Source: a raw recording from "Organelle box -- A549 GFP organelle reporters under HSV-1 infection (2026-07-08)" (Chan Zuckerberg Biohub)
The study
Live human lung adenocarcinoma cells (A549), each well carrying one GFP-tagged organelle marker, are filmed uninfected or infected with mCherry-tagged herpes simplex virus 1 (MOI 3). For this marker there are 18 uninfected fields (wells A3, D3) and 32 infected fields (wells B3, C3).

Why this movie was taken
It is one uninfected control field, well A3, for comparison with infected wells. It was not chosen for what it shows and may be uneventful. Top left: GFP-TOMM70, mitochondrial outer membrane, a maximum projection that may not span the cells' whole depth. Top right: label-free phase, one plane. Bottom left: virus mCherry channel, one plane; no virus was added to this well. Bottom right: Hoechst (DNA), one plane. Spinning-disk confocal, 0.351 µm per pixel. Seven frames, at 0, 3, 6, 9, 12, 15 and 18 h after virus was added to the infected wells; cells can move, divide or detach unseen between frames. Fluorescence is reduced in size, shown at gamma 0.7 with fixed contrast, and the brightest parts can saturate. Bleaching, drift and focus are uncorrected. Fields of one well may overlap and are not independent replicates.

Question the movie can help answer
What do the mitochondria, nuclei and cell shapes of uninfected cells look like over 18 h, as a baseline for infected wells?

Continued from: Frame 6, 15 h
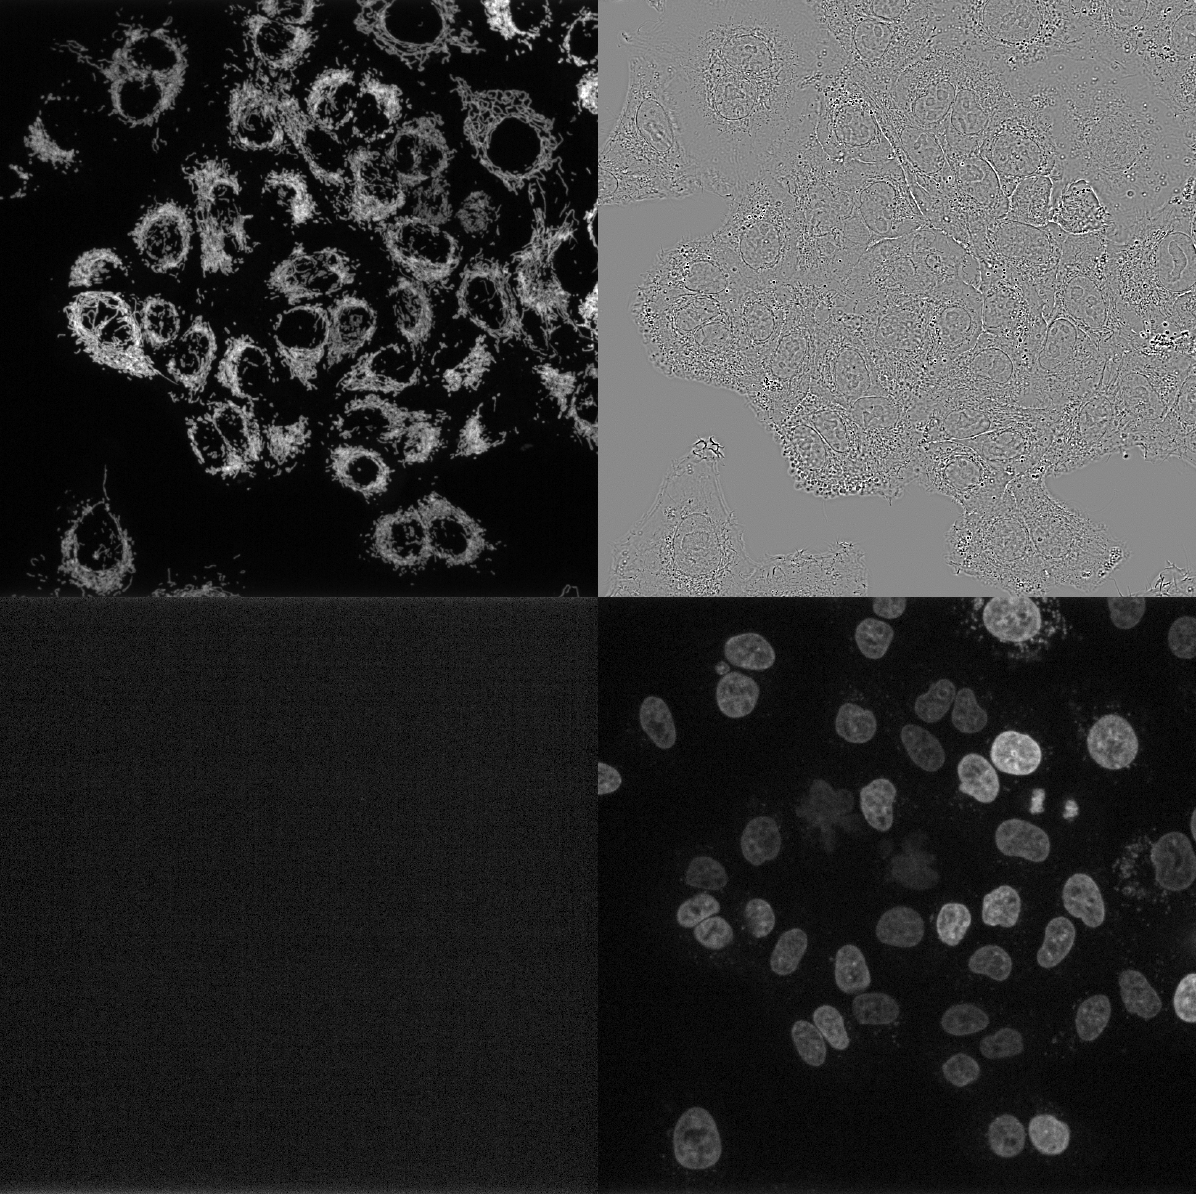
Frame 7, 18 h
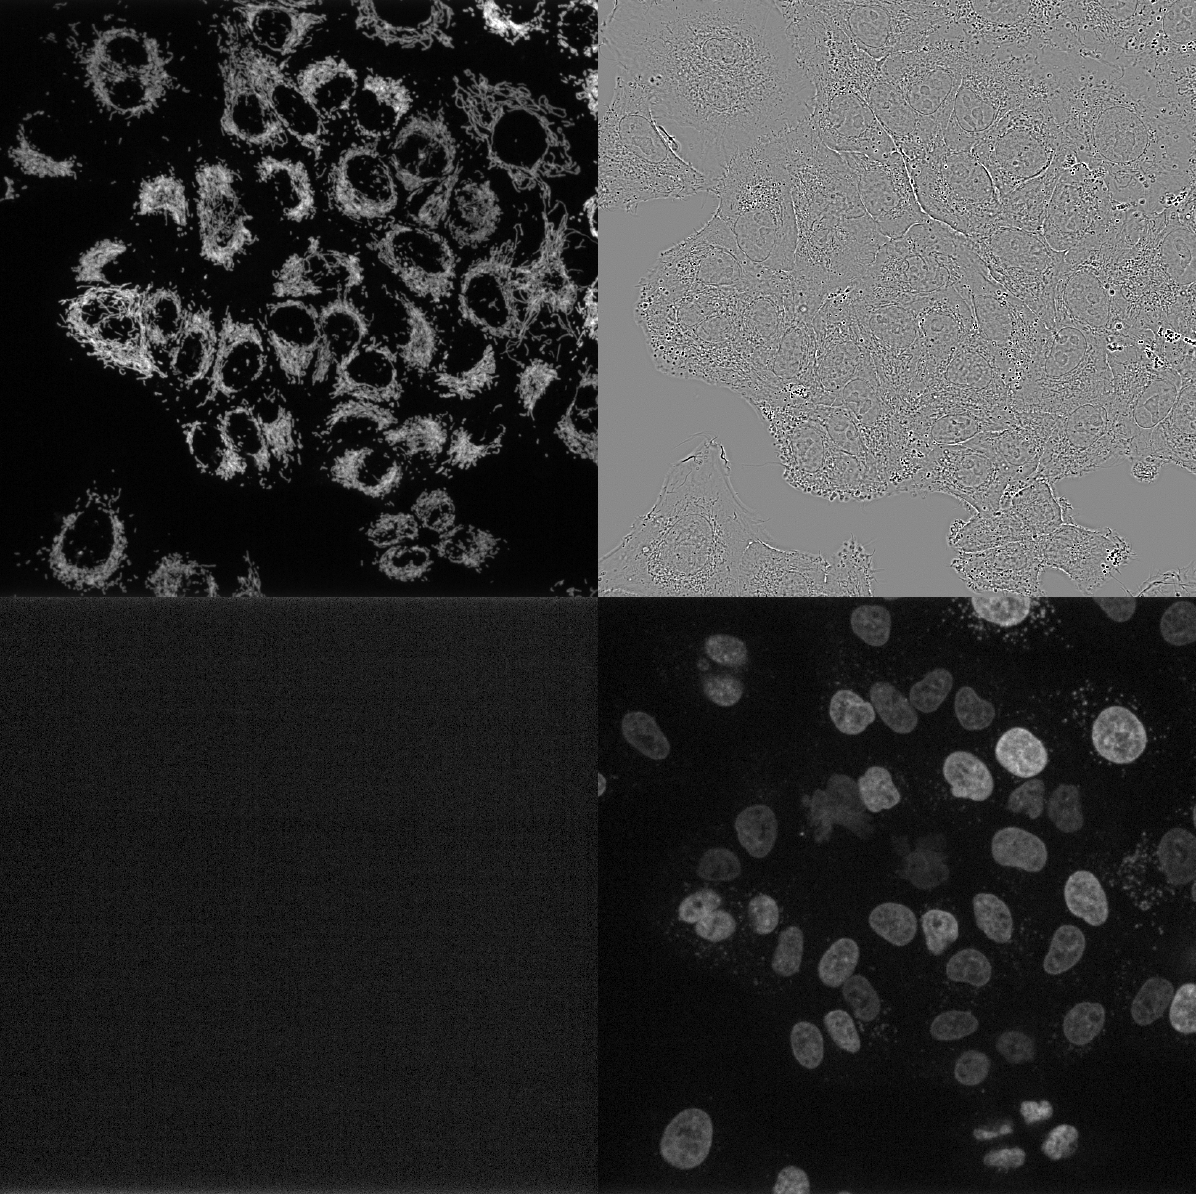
These uninfected cells are still proliferating, with no mCherry signal above background. The two adjoining cells below the island have divided almost together: four small chromatin masses each have a separate cluster of short mitochondria. The parallel bars of one pair remain compact, probably in telophase, while the masses of the other pair are somewhat rounder and larger, suggesting that it is slightly further along. Such close timing could mean they were sisters, but these two frames do not establish their lineage. The upper-island telophase pair now has flattened bodies and dim interphase nuclei with mitochondria gathered nearby, supporting its reading at 15 h.

At the left margin, the paired nuclei still touch inside one long-tubule network. That modestly favours a binucleate cell, though overlapping daughters remain possible.

Non-dividing cells rearrange too: near that margin, one mitochondrial ring became a one-sided cap, while a crescent lower in the island closed around its nucleus. Motor-driven transport or cell movement could explain both. The dim nuclei remain lobed and Hoechst specks persist, so mitochondrial caps, odd nuclei and specks alone cannot indicate infection.

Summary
These A549 cells kept cycling while their motile, motor-positioned mitochondrial networks were repeatedly reshaped. Nuclei in the field rose from about 34 at 0 h to about 50 at 18 h. I inferred about seventeen divisions, though movement across the edges affects the count. Two rounded cells at 0 h were probably finishing another. Paired daughters had already replaced two mothers by 3 h. Late mitosis was caught at 6 h, one rounded early mitosis and several anaphase or telophase cells at 9 h, further telophases at 12 and 15 h, and two neighbours dividing almost together at 18 h.

In mitotic cells, TOMM70-labelled mitochondria became short pieces and separated with the chromatin. By the next frame, most daughters had flattened, formed interphase nuclei and gathered mitochondria around or beside them. Drp1-driven fission, known from other dividing cells (PMC8595210), probably contributes. Between divisions, rings became caps, crescents closed and some tubules lengthened. The island spread and stayed cohesive, with no clear cell death and no mCherry signal above background.

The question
The movie answers this clearly for this field but only partly for the condition, because one field cannot give the spread across wells. Normal cells are flat, mostly with smooth oval nuclei, textured chromatin and perinuclear mitochondria ranging from short and dense to long and looping (0–18 h). Rounding, compact bright chromatin and short mitochondria are normal when they belong to mitosis (6–18 h). Caps, lobed nuclei and Hoechst specks also occur without virus, here and in two other control fields from wells A3 and D3. This matters because HSV-1 elongates mitochondria and draws them toward the nucleus in mouse fibroblasts (PMC11045090). In one infected field, by contrast, mCherry rose from 9 h and many nuclei had rim-stained DNA by 12 h; neither appears here. Three-hour gaps hide most mitoses, maximum projection may distort apparent network density, and fading Hoechst makes nuclear brightness a poor comparison over time.

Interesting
1. The most heavily specked cells carry long tubules and did not visibly divide. One on the upper right enlarged its nucleus from about 170 to 300 µm² while its tubules lengthened (0–18 h). This could be arrest or senescence, in which other cells elongate their mitochondria (PMC11164864), perhaps promoted by dye and light, since Hoechst can damage DNA (PMC5962532). Slow G2 is also possible: a central nucleus reached about 280 µm² and then divided. Weaker specks also lay beside cells that later divided, so the association is tentative. Test with p21, γH2AX and EdU, dye-free controls, and lysosome and mitochondrial-DNA markers.

2. A large flat upper-left cell appears to hold two nuclei and a small DNA body from 0 to 18 h, with one mitochondrial envelope around both nuclei from 9 h. Failed cytokinesis with a micronucleus is likely, but not proven. Test with membrane, lamin and centromere labels; cGAS staining would show whether the body is sensed, which matters for a DNA virus.

3. Two dim sister nuclei are already lobed at 3 h and do not divide. One grows deeper lobes by 12–18 h; the other becomes almost smooth at 6 h and then lobes again. Dye efflux could explain dimness, as about 6% of A549 cells were Hoechst-low in one sorting study (PMC6000669), and a faulty division or lamina defects the lobing; confidence is low. Test with ABCG2 inhibition, lamin A/C staining and H2B.

